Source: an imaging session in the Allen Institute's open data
# The mouse quits by degrees, and its visual cortex keeps reporting

By the official score, this mouse barely did its task. It was meant to lick whenever a picture changed, and it licked in time for 21 of 343 changes. Its legs tell another story. It ran 1.9 km in the hour, and for 53 of its early "misses" it braked from full speed almost to a halt. Timely licks became rare after seven minutes, while brakes and late licks lingered for about half an hour. The primary visual cortex went on marking about nine changes in ten to the end.

That separates three things which normally travel together: registering an event, reacting to it, and collecting the reward. The change signal left behind when the last two drop out looks like plain sensory adaptation. It stands out most from repeats near the cortical surface, and it remembers each picture for minutes.

## The circuit and the experiment

In the textbook scheme, signals from the thalamus enter primary visual cortex (V1) mainly in layer 4. They pass up to layers 2 and 3, which feed other cortical areas, and down to layer 5, which also sends output to the rest of the brain.

This session followed 4,022 neurons in a column of V1 about 400 µm wide, at eight nominal depths from 47 to 318 µm, each sampled 9.5 times a second. The five-month-old female mouse carried a fast calcium indicator, jGCaMP8s, tethered in the cell bodies of excitatory and inhibitory neurons alike. The two classes cannot be told apart here, and silent cells are probably undercounted. Responses are given as the percentage rise in fluorescence.

The mouse was still in training, at the stage that introduces natural photographs. One of eight images flashed for 250 ms every 750 ms, with grey in between. After a dozen or so repeats it was replaced by another, and a lick within 750 ms earned water. Five minutes of grey screen came before and after the task, and a short film closed the session. All measurements below come from this one mouse on this one day.

## 1. The brake outlasts the timely lick

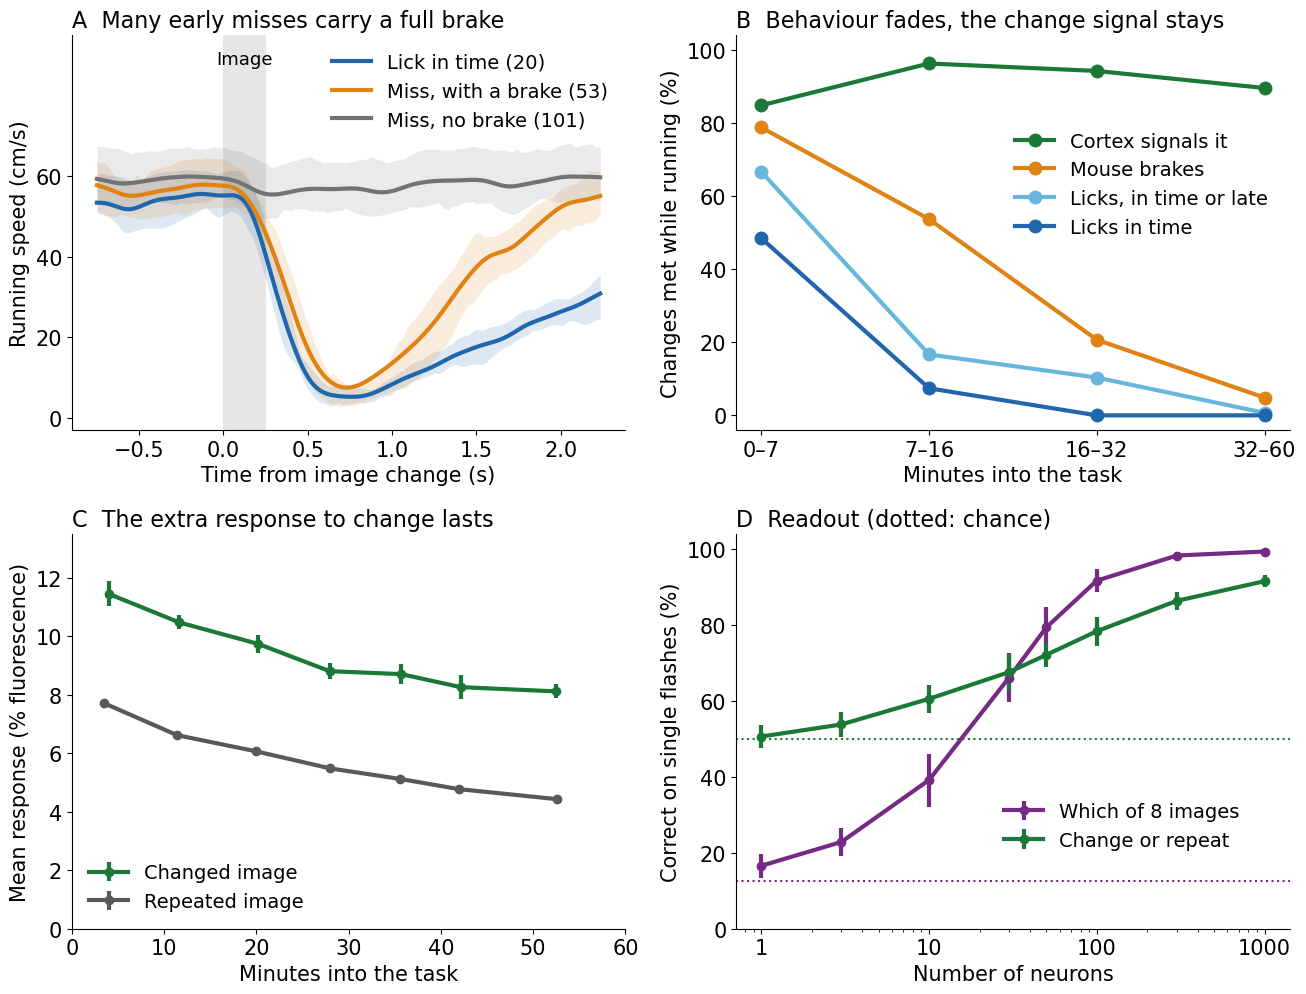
The mouse ran at a median of 57 cm/s. When it reacted to a change, the reaction was close to all or none: speed dropped to about 3 cm/s, or hardly dropped at all (panel A). A brake here means losing at least half the speed within 750 ms, from a start above 30 cm/s. Braking began roughly 150 ms after the new image appeared and was half complete by 360 to 400 ms. Successful licks came later, at a median of 630 ms.

All 20 successful licks made from a run came with a brake. So did 53 misses in the first 32 minutes. On 20 of those the mouse licked just too late, and on the other 33 it did not lick within two seconds.

The two reactions faded at different rates (panel B). In the first seven minutes the running mouse braked for 79% of changes and licked in time for 48%. Over the next nine minutes the figures were 54% and 7%. From minute 16 to 32 it still braked for 20% of changes, against 3% of repeats, but made no timely lick from a run. After that it braked for 5% of changes and 4% of repeats.

Licking grew rarer and slower, but lasted about as long as braking. A lick followed 85% of brakes in the first seven minutes and 38% in the next 25. Its median delay slipped from 670 to 820 ms, just past the deadline.

Mice in this task are known to stop running when they respond, and to lose motivation as a session goes on (Groblewski and colleagues, 2020). Here the stop often came alone. A plausible guess is that the brake is the first link in a learned chain of stop, then lick, and that the chain weakens from its far end. The mouse had received only 0.17 ml, so satiety seems a poor explanation. Stopping from such a speed may have left too little time to meet the deadline, so that the effort ceased to pay.

## 2. V1 marks changes just as well after the mouse has stopped reacting

Across all neurons, the first flash of a new image evoked 1.7 times the response to a repeat. On changes that drew no brake, 39% of neurons responded significantly more than to repeats and only 3% less. The extra activity appeared within 100 ms, ahead of any braking.

A weighted sum of all the neurons, tested on flashes it had not been fitted to and allowed 1% false alarms, caught 85% of changes in the first seven minutes. In the last 28 minutes, when the mouse all but ignored changes, it caught 90%. The same cells carried the signal throughout: weights learned early worked late, and the reverse.

The cortex did not stay entirely the same (panel C). The mean response to a repeat fell from 7.7% in the first seven minutes to 4.4% in the last quarter hour. The response to a change fell from 11.5% to 8.1%. The gap between them hardly moved, staying near four points. Fading optics are an unlikely cause, since the focus drifted by less than 1 µm and overall brightness fell by only about 5%. Slow habituation or falling arousal could each produce the decline.

Whatever stopped the behaviour therefore did not remove the evidence from V1. It probably acted further on, where evidence is turned into action.

## 3. The size of the signal says little about whether the mouse will brake

During the first 32 minutes, V1 flagged 96% of the changes that drew a brake and 92% of those that did not. With image, time and speed accounted for, the mean response was 8% larger before a brake. That difference was marginal and vanished when spiking was estimated from the fluorescence. Rewarded changes evoked about one point more than braking misses on the same footing, which was also marginal.

The pattern of activity 50 to 155 ms after a change did predict braking weakly (correlation 0.25, p about 0.01), whereas activity before the change did not do so reliably. That could reflect better evidence or the first motor commands. Half a second later the correlation was 0.84, but by then the neurons could simply be reporting the stop.

The picture itself mattered a good deal. One image drew a brake on 1 of 22 appearances, another on 15 of 20. The neglected image was also by far the weakest driver of this patch of cortex, which flagged only about 60% of changes to it. Yet the three strongest drivers drew brakes only 22 to 35% of the time, so the mouse was not simply reacting to total activity here. This column sees a small part of the screen, and the decision may have rested on other parts.

## 4. The change signal mostly fades in one flash and takes minutes to recover

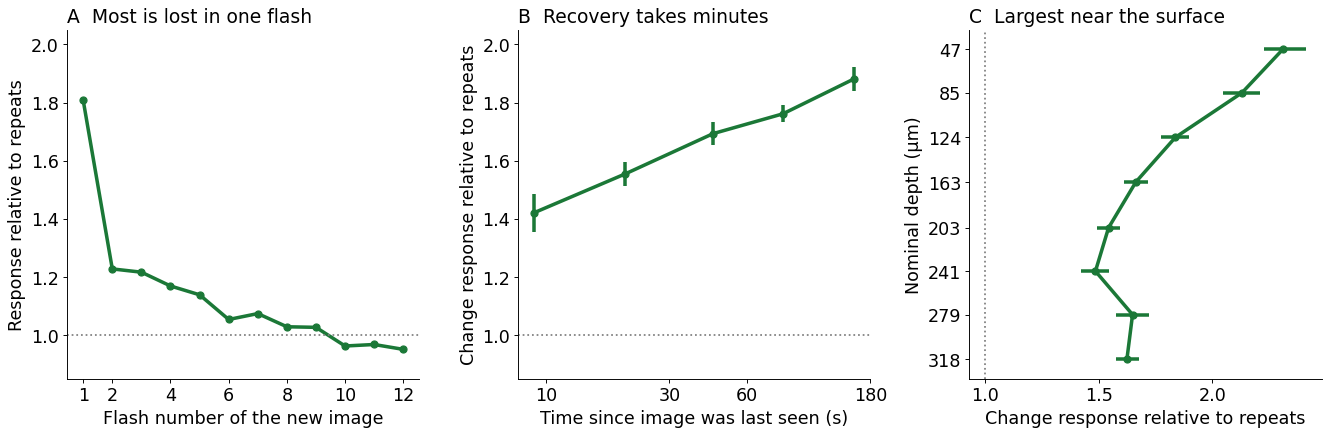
Neurons signalled a change mainly by giving more of their usual answer. In responsive cells, the preferred image evoked 30% as a repeat and 46% as a change, while the least preferred image evoked no rise either way. On average, then, the cells reported which image was new and gave no general alarm.

About 70% of the extra response was gone by the second flash, and the rest drained away over roughly eight more (panel A, from the last 28 minutes). Recovery was far slower (panel B). An image that returned after about 9 seconds evoked 1.42 times the repeat response. After 44 seconds it evoked 1.69 times, and after two and a half minutes 1.88 times. Each doubling of the absence added about 6% to the response, with no plateau in sight, although other images had filled the interval.

This slow recovery held in both halves of the session, on changes without a brake, and among absences longer than 30 seconds. It was absent from the flash just before the change, which argues against a drift in general excitability. By contrast, the number of repeats leading up to the change, mostly between 10 and 26, made little or no difference. Over that range the cells tracked how long an image had been away and showed no clear sign of growing expectation.

Modelling of this task suggests that synapses which weaken with use can hold the memory of the last image for seconds (Hu and colleagues, 2021). That fits the one-flash drop. The minutes-long tail needs a slower process as well, perhaps a longer-lived weakening of the same synapses or a build-up of image-specific inhibition.

The contrast between change and repeat also depended on depth (panel C). It was 1.5-fold at 203 and 241 µm, and rose steadily to 2.1-fold at 85 µm and 2.3-fold among the sparse cells at 47 µm. The deepest cells gave about 1.6-fold. The added response itself was roughly three to four points at every depth, and superficial cells had weaker responses to repeats, which inflates a ratio. But the gradient survived among responses of similar size: 1.9-fold at 85 µm against 1.4-fold at 203 µm. Adaptation probably compounds as signals climb from the input layer, with each synapse discarding more of what is old.

## 5. A thin band answers first, and deep cells dip after each image

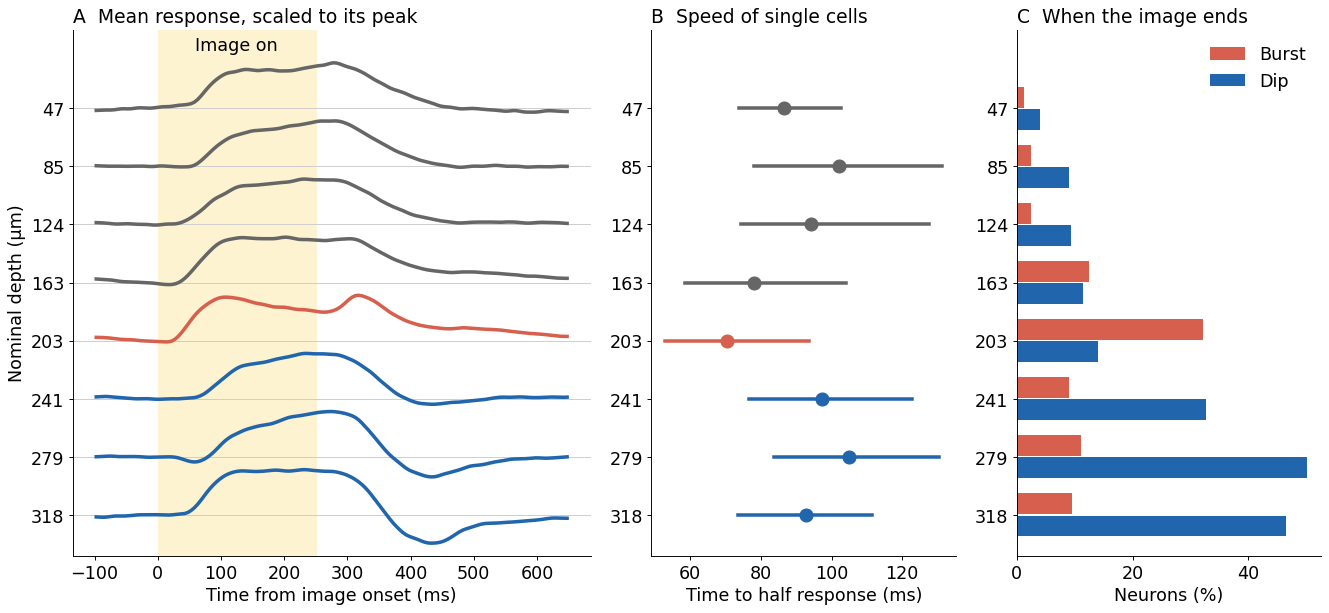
Cells only 40 µm apart in depth kept different time (panel A). The population at 203 µm reached half its initial response 58 ms after image onset. The population at 85 µm took 93 ms, and the one at 279 µm took 113 ms. Such fine timing is measurable because thousands of flashes fell at different moments between samples. Single cells overlapped widely but kept that order, with medians of 70, 102 and 105 ms for their preferred image (panel B).

The fast band also marked the end of each image. Its activity sagged during the flash and then peaked again about 70 ms after the image vanished. This second burst, a repeatable rise of at least two points, appeared in 32% of neurons at 203 µm and under 3% of those at 124 µm and above (panel C). Stray light from the screen dimmed during every image, so the burst may partly answer a brightening as the grey returned.

Deep cells did the opposite. About half of those at 279 and 318 µm dipped after the image and then recovered, against 9% at 85 and 124 µm. The trough came about 180 ms after the image ended and lay below their activity on a steady grey screen. It appeared even in cells that the image had not excited, so it cannot be just a cell's own fatigue.

These differences survived full subtraction of the surrounding tissue's glow, which also cancels the stray light. The order of timing largely recurred during the film, when the fast band led the cells at 85 µm by about 35 ms and those at 279 µm by about 80 ms. The deepest cells were an exception to a simple relay. They reached half response to flashes at 78 ms and did not lag during the film.

The fast band behaves like layer 4. The cells at the two deepest levels resemble layer 5, and their outlines are larger, 120 µm² at 318 µm against 86 µm² in the band. These identities are inferred. Layer 4 normally lies well below 200 µm, so if they are right, either the nominal depths are too shallow or this piece of cortex is thin or compressed.

In whisker cortex, layer 4 suppresses layer 5 through inhibitory interneurons (Pluta and colleagues, 2015), which makes it tempting to blame the dip on the burst. Across images, the dip tracked the deep cells' own response (correlation about 0.7) better than it tracked the burst (0.1). That hints at shared local inhibition outlasting the excitation, but eight images are too few to rule out either source.

## 6. A few cells carry each flash, and a hundred name the image

Two thirds of the neurons (66%) gave a reliable response of at least 10% to some image. Each image drove 9 to 27% of the population that strongly, and the typical responsive cell answered two of the eight. About 9% of the neurons supplied half of the summed response to an image. The responsive share rose from 48% at 85 µm to 83% at 241 µm, and was about 75% deeper down.

Single flashes were sparser still. Only 4.4% of neurons rose clearly above their noise on a given repeat, and 7.5% on a change. The median neuron produced 7.9 clear calcium transients a minute during the task and 2.8 on the grey screen. A typical one peaked at 83% and lasted about 0.23 s at half height. Smaller events will have been missed.

The quiet cells were not blind. During the film, 95% of all neurons responded repeatably, including 89% of those that the eight photographs failed to drive strongly. Their silence probably reflects narrow tuning meeting a small set of still pictures. Preferences were finely intermixed: close neighbours shared a favourite image 15% of the time, and distant cells 13%.

Ten random neurons identified a single flash about 40% of the time, where chance is 12.5%. Fifty reached about 80%, a hundred 93% and three hundred 98% (first figure, panel D). Telling a change from a repeat was harder, although it is only a two-way choice. It took a hundred neurons to reach 79% and a thousand to reach 92%. That is the expected cost if change is a modest gain on whichever few cells an image happens to drive.

## 7. Running speed changes which cells are active, more than how much

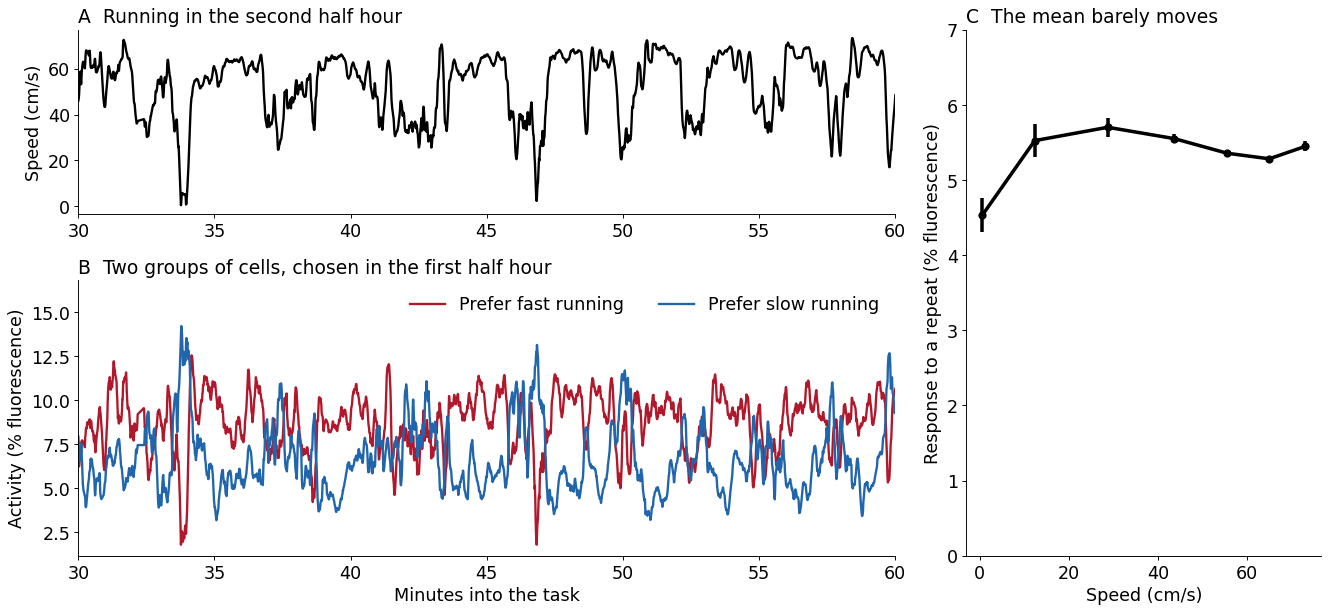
In the second half hour, the mouse's fast running was broken by a slower spell every few minutes (panel A). The mean visual response barely followed speed. It stayed between 5.3 and 5.7% from a walk to more than 70 cm/s (panel C).

Beneath that flat mean, 24% of neurons grew more active with speed and 26% less active. The quarter of cells at each extreme, chosen in the first half hour, traded places throughout the second (panel B). Their group averages correlated with speed at +0.65 and −0.68, while the whole population correlated at −0.07. A hundred random neurons accounted for half the variance in speed, and all of them together for 83%. Cells favouring speed outnumbered their opposites at 241 and 279 µm, and the balance reversed between 85 and 203 µm.

Cells largely kept their preference on the grey screen (correlation 0.65), so it does not depend on the images. Tissue shifting in and out of focus could mimic such a split, but would hardly change how often cells fire. In fast running, abrupt calcium transients became about 25% more frequent in one group and 40% rarer in the other. Movement or arousal signals that excite some cells and recruit inhibition onto others would produce such a balance.

The code did weaken as the mouse slowed. At a walk the image-specific pattern kept about four fifths of its usual strength. On the 3% of flashes when the mouse stood, it kept a little over half, and the mean response slipped to 4.5%. Better coding during running is known across mouse visual cortex (Christensen and Pillow, 2022). Here, though, more than half of the still flashes closely followed licking, and stillness cannot be isolated as the cause.

## What remains open

No pupil or eye measurements were available. Arousal is therefore visible only through running and licking, and shifts of gaze could contribute to the effects of speed and braking. Disengagement was also inseparable from elapsed time, because the mouse never returned to the task. Finally, nothing here shows that the mouse used these particular neurons. The session shows that they held an accurate record of what was on the screen and a trace of how recently it had been seen, whether or not the animal acted on it.

